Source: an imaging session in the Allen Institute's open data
# A missing picture and the start of a film excite VIP interneurons by different rules

A mouse that knew a steady rhythm of flashed pictures met two disruptions in one session. For the first time in its training, some of the pictures failed to appear. Later, after five minutes of blank screen, a film began. Both events strongly excited the VIP interneurons of its visual cortex, a cell class often described as signalling surprise. Yet the two responses followed different rules.

The missing picture mainly drove cells in primary visual cortex and its lateral neighbour. That response did not wear off over 201 repetitions, but it all but vanished whenever the mouse stood still. The film drove cells in all four areas imaged, most strongly in the two more anterior ones, and most of that response was gone after one 30-second showing. The first looks like a running-driven circuit escaping from suppression. The second could signal novelty, or simply that something has begun.

## The cells and the experiment

VIP cells, named for the vasoactive intestinal peptide they make, are inhibitory neurons concentrated in the upper cortical layers. Other work has shown that they inhibit somatostatin interneurons, which in turn inhibit pyramidal cells. Active VIP cells can therefore loosen the brake on the local circuit. Somatostatin cells inhibit them in return, so the two classes compete. In primary visual cortex, running and faint stimuli favour VIP cells, whereas high contrast suppresses them (Millman and colleagues, eLife, 2020).

Here a calcium indicator reported the activity of 63 VIP cells, 163 to 267 micrometres deep, in a four-month-old female mouse. Eleven lay in primary visual cortex (V1), 23 in the lateromedial area (LM), 11 in the anterolateral area (AL) and 18 in the anteromedial area (AM). V1 contributed one upper field of view, and each other area an upper and a deeper one. All were imaged together, about 11 times a second. Activity is given as the rise in fluorescence, in percent of each cell's resting level.

For an hour, one of eight familiar photographs flashed for a quarter of a second, with half a second of grey between flashes. The mouse earned water by licking when the photograph changed. Five minutes of grey preceded and followed the task, and the film then played ten times.

The mouse ran for 82% of the task. It caught 76% of the changes in the first 37 minutes, then largely quit and caught 9%. It went on running and its pupil widened, so it had not become drowsy.

## The response to a missing picture needs no practice

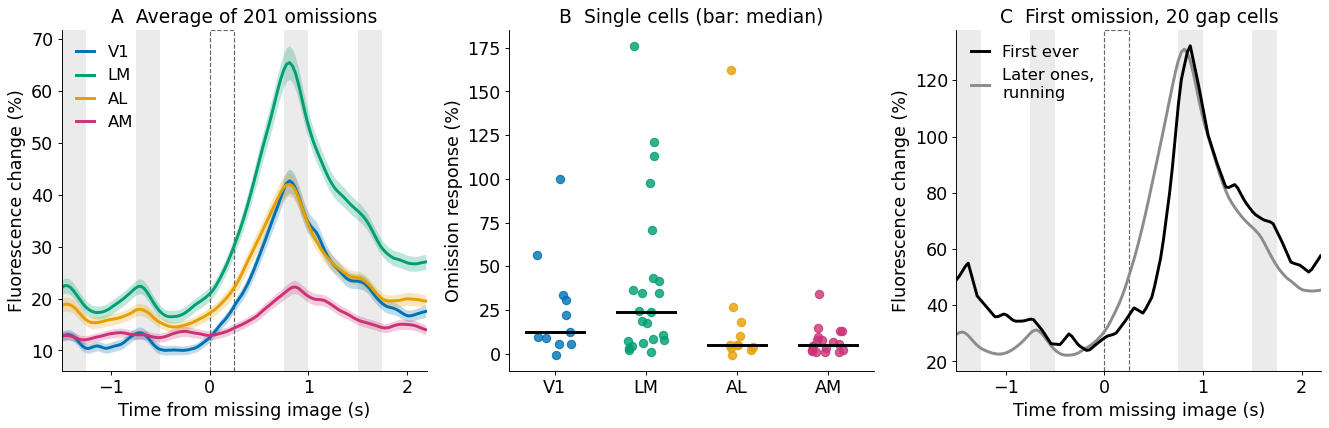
VIP cells are known to ramp up between familiar pictures and to keep climbing when one is omitted (Garrett and colleagues, eLife, 2020). These cells did the same. In the figure, grey bars mark pictures and the dashed box marks the missing one. Activity began to rise about a third of a second before each picture was due. If none came, it climbed for another 0.8 seconds, until the next picture cut it off. Omissions excited 53 of the 63 cells and suppressed none.

The response was very unevenly shared. The median cell rose by 24% in LM and 12% in V1, but only 5% in AL and AM. One exceptional cell lifts the AL average in the figure to the level of V1. Six cells supplied half of the summed response. Twenty rose by more than 20%, and I will call these gap cells. They made up half of the cells in V1 and LM (17 of 34) but a tenth of those in AL and AM (3 of 29).

The very first omission came six seconds into the task. Its ramp started a little late, but it raised the gap cells by 76%, close to the session average of 89% for a running mouse. The response did not then fade as omissions became commonplace. During running it averaged 74% over the first ten omissions, 103% over the rest of the working period and 77% thereafter. A second omission within three seconds of another reached nearly the usual peak, 107% against 123%, although it started higher and so rose only about half as far.

The gap cells were also cells that favoured a plain grey screen. During running they sat at 30% while pictures flashed, but averaged 101% and 72% in the two long grey periods, when no picture was due. Across all cells, preference for grey predicted the omission response with a rank correlation of 0.65.

The simplest reading is that each familiar picture pushes these cells down, probably through somatostatin cells, and an omission gives them time to come back up. Electrode recordings in the same task likewise found that firing in visual cortex ramps smoothly through an omission (Nitzan and Buzsáki, Science Advances, 2025). The ramp peaked at 131% during running, above either grey average, but that need not reflect expectation of a picture. On plain grey, the cells exceeded this level for about an eighth of the time the mouse ran.

## Running switches the ramp on

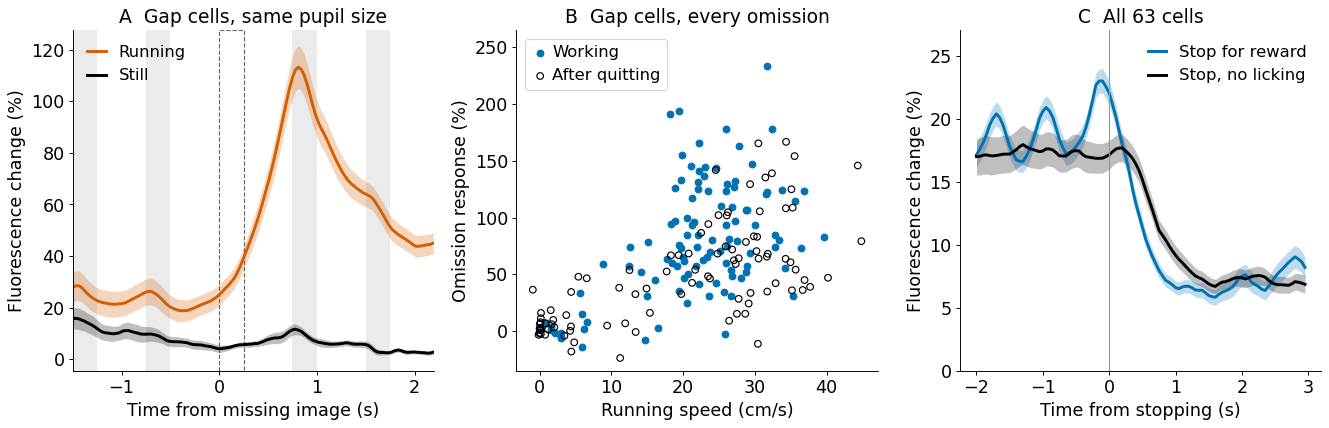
Gap cells rose by 89% over 123 omissions during steady running, and by 4% over 17 omissions when the mouse was still. A working mouse often stops in order to drink, which could confuse the comparison. But the difference held late in the session, with no licking and with average pupil diameters about 1% apart: 77% when running and 5% when still. The gap cells of LM lost their response entirely, while those of V1 kept about a fifth.

Running acted more like a switch than a dial. Most of the response appeared between about 10 and 20 centimetres per second, and faster running added little. The switch was also quick. Running at the moment the picture was due predicted the response with a correlation of 0.69, against 0.25 for running two seconds earlier. Taking part in the task mattered far less. After the mouse quit, the response during running fell only from 98% to 77%, and slow drift could account for some of that.

The same dependence probably explains what happened at rewards. VIP cells across the cortex are excited by reward during early learning of an auditory task (Szadai and colleagues, eLife, 2022). In this trained mouse, 50 of the 63 cells were quieter two seconds after a rewarded change, and the population fell from 19% to 7%. But the mouse stopped to drink, and 80 stops without any licking produced almost the same fall, from 17% to 7%.

Gap cells thus seem to need two things at once: locomotor drive and the absence of a suppressing picture. Other work attributes the locomotor drive partly to acetylcholine. If that input holds the cells near threshold, lifting inhibition would release firing in a running mouse and do little in a still one. A downstream neuron could not rely on these cells to report that a picture was missing.

## One showing of a film uses up most of the response

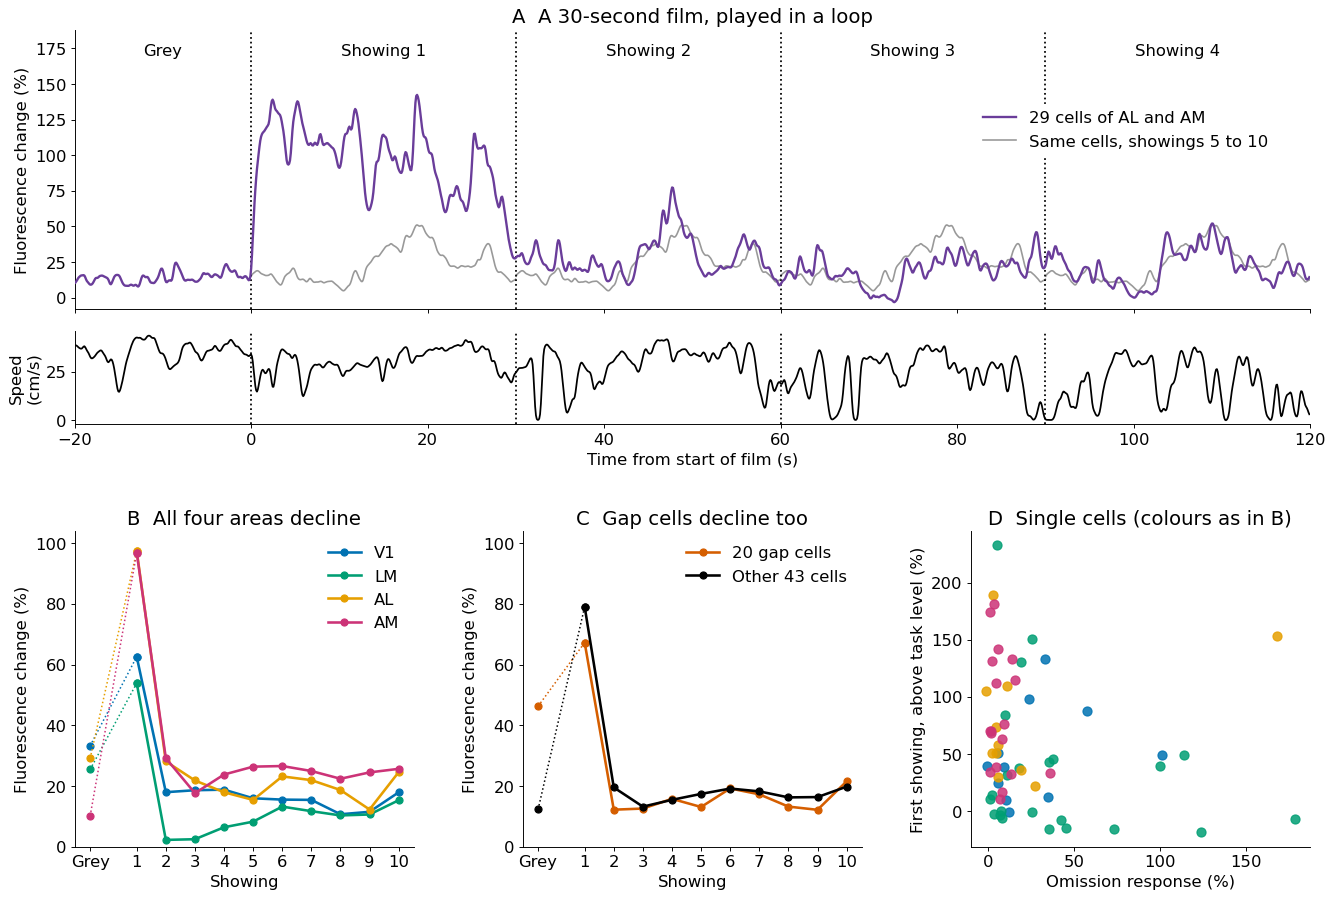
The strongest sustained activity in AL and AM had nothing to do with the task. When the film began, AM cells rose within about 0.2 seconds. Cells in the two areas averaged 97% through the first showing, more than twice their level in any half minute of the task. On the second showing they averaged 29%, and on the remaining eight, 19% to 25%.

The other areas followed the same course from a lower start. V1 fell from 63% to 18%, and LM from 54% to 2%. The first showing was the strongest of the ten for 51 of the 63 cells, where chance would give about six. Depth may matter as much as area. The deeper LM cells averaged 101% in the first showing, on a par with AL and AM, while the upper ones averaged 33%. AM showed a similar split, 137% against 71%, but AL did not.

Running and pupil size do not account for the drop. The mouse averaged 30 centimetres per second in the first showing and 29 in the second, and mean pupil diameter differed by less than 1%. Movement of the brain was similar, and the glow from surrounding tissue changed by less than a tenth as much as the cells did.

The timing is suggestive. Compared with the same scenes in late showings, activity in AL and AM was higher by 97, 74 and 51 percentage points in successive thirds of the first showing. In the next ten seconds the excess was about 12. A gradual decline therefore ended in a steeper fall at about the moment the scenes began to repeat.

VIP cells are known to be driven by novel photographs and suppressed by familiar ones, in comparisons between sessions (Garrett and colleagues, 2020). Here something resembling that change took half a minute. My guess is that the inputs carrying each scene weaken after a single use. The rival is a general alerting response to anything that ends a long blank, and it has some support. The pupil widened briefly at film onset. AM cells also reached 92% when the familiar task pictures first appeared, although that burst had fallen to 26% after 10 to 20 seconds. The film began only once, and the mouse may have seen it on earlier days, so this session cannot separate the two accounts.

## Film cells and gap cells are overlapping groups

The first showing lifted 26 cells more than 50 points above their task level, and I will call these film cells. Eighteen of them lay in AL or AM, so the weak omission response there cannot be blamed on unhealthy or poorly imaged cells. Five were also gap cells, not clearly fewer than the eight expected by chance, and one AL cell was among the strongest responders to both events. Across cells the two responses were weakly opposed, with a rank correlation of −0.28, but within an area they were essentially unrelated.

Gap cells gained less from the film partly because they were already active on grey. They went from 46% in the last minute of grey to 67% in the first showing, while the other cells went from 12% to 79%. On the second showing the two groups fell alike, to 12% and 19%. Whatever weakens after one showing therefore reaches both.

The groups did differ during ordinary flashes. The 21 film cells that were not gap cells followed fluctuations of the pupil more closely than gap cells did, with median correlations of 0.19 and 0.06. Cells in neither group lay between, at 0.14. These film cells also fluctuated together over longer distances. Beyond what running, licking and the picture explained, those in different areas correlated at 0.16, compared with 0.22 within an area. For gap cells the figures were 0.10 and 0.26.

AM cells were also the clearest reporters of a change of picture. Eight of the 18 responded to changes, compared with none of the 11 in V1. The average rise in AM was small, about 6% for a detected change. It was 1% when the mouse licked at an unchanged picture, so licking did not cause it. Only about 2% remained when the mouse ran through a change without licking.

A plausible arrangement is that film cells combine excitation by fresh visual input with a broadcast arousal signal, while gap cells are governed more by local inhibition. Whether these tendencies reflect molecular subtypes, or similar cells wired differently by area and depth, is unknown.

## Gap responses and picture preferences are partly local

Even in a running mouse, omission responses varied widely, with the middle four fifths spanning 37% to 145%. Neighbours tended to vary together. Beyond the effects of speed, pupil, picture and time, gap cells in one area correlated at 0.25 from omission to omission. Those in different areas correlated at 0.12, where chance stayed within 0.02 of zero. A large response in LM was only a weak guide to the response in V1.

The picture being repeated also set the level of activity between omissions. Nine of the 11 V1 cells were most active with the same photograph. It held the V1 group at 32%, against 12% for the other seven, at similar running speeds and in both halves of the task. Agreement between neighbours' picture preferences fell from a correlation of 0.59 in V1 to 0.19 in LM, 0.12 in AL and zero in AM.

Neighbouring V1 cells view nearly the same small patch of screen. A photograph with little contrast in that patch might spare them all from suppression, although I could not inspect the pictures to check. The omission response kept little of this preference. Only four of the 20 gap cells depended clearly on which picture had come before, and a cell's favourite picture did not generally give its largest ramp.

## A tall ramp tends to precede a mistaken lick

The working mouse often treated the picture after a gap as a change. It licked at 57% of such pictures, compared with 14% of ordinary repeats. Gap cells tended to be more active before these errors. In a running mouse, they had climbed by 101% before the 36 returning pictures that drew a lick, and by 71% before the 22 that did not. The difference was present before the picture appeared, and speed, slowing, pupil size and time in the session did not explain it. It shrank and became uncertain, however, when the identity of the picture was allowed for as well. The small ramp between ordinary flashes was also taller before a false lick, 12% against 9%.

A taller ramp did not demonstrably improve detection. It was twice as large before caught changes as before missed ones, but that difference came mostly from running. With the mouse working and running in both cases, the ramps were 10.9% and 10.5%, though only 16 misses remained for comparison.

By loosening inhibition, a tall ramp might enlarge the pyramidal response to the next picture, so that a repeat resembles a change. Equally, a readiness to lick arising elsewhere in the brain might drive both the ramp and the lick.

## Three cells at the extremes

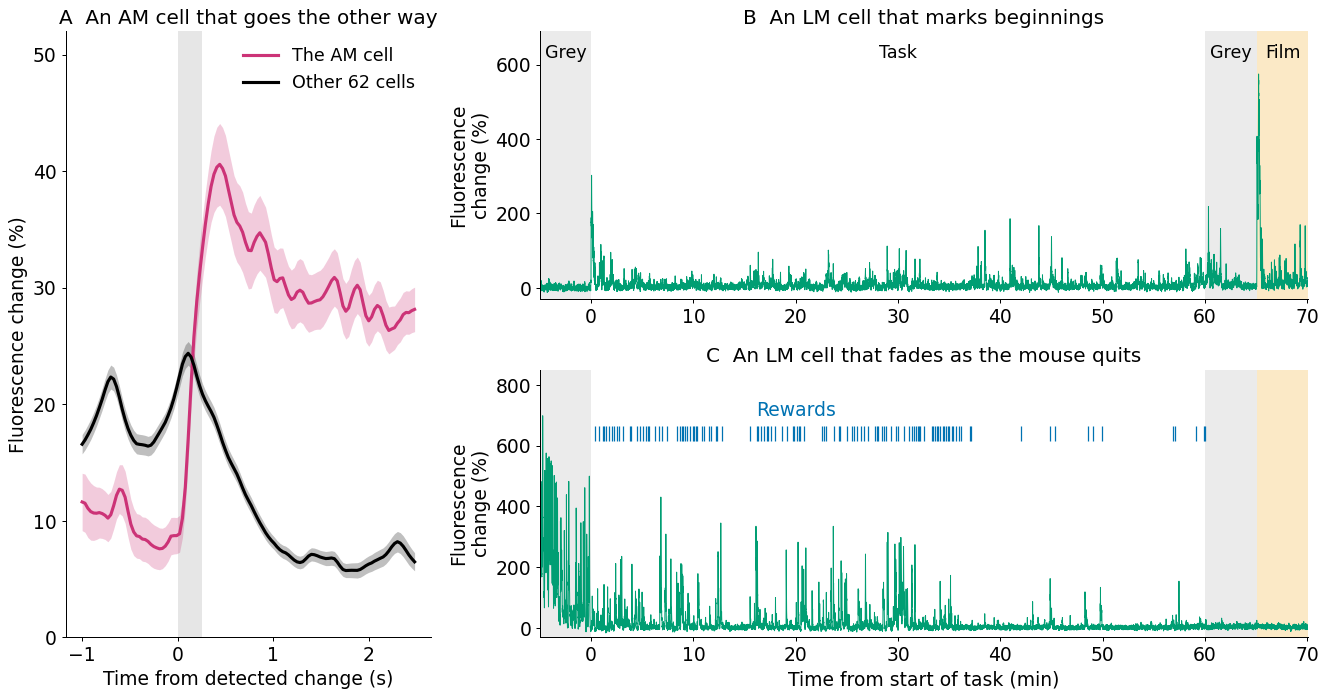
One AM cell was the only cell of the 63 that was much more active in stillness than in running, 22% against 9%. It also gave the largest response to a change of picture. Its signal reached half height 0.16 seconds after a detected change, just before the mouse was halfway through braking, at 0.24 seconds, and well before its lick at 0.46 seconds. It rose by 28% for detected changes and by 6% for either misses or false licks. It may receive strong change-related input while lacking the locomotor drive of its neighbours.

One LM cell marked beginnings especially cleanly, though several other film cells also burst at both. It reached about 290% when the task started and 560% when the film started, yet stayed below 75% for 99% of the task. Omissions moved it by only 4%. It shared a field of view with some of the strongest gap cells, so area alone does not determine a cell's role.

Another LM cell faded around the time the mouse gave up. It produced 95 large calcium transients in the 37 working minutes and six in the remaining 23, although the mouse kept running. Five of those six came within half a minute of a late reward, in windows covering about a third of that period, which hints at a motivational input. But the cell was very active before the task began, and its decline started about five minutes before the mouse quit. Its resting brightness fell by a fifth over the hour, and five other LM gap cells lost roughly half or more of their omission response. A drift in focus or a slow change shared across the area could also explain it.

## What this session suggests

These observations come from one mouse, with one small field of view per area and depth, so differences between areas may partly be differences between patches of cortex. Somatostatin and pyramidal cells were not recorded, so the circuit mechanisms are inferences.

Within those limits, VIP cells did not act as a single surprise channel. About a third, mostly in V1 and LM, were strongly released when a running animal's visual input paused, however often that had happened before. The start of a film reached a broader, overlapping set, most consistently in AL and AM, and those cells had largely settled by the time it repeated. If VIP cells disinhibit their neighbours on both occasions, different parts of visual cortex are favoured at different moments.

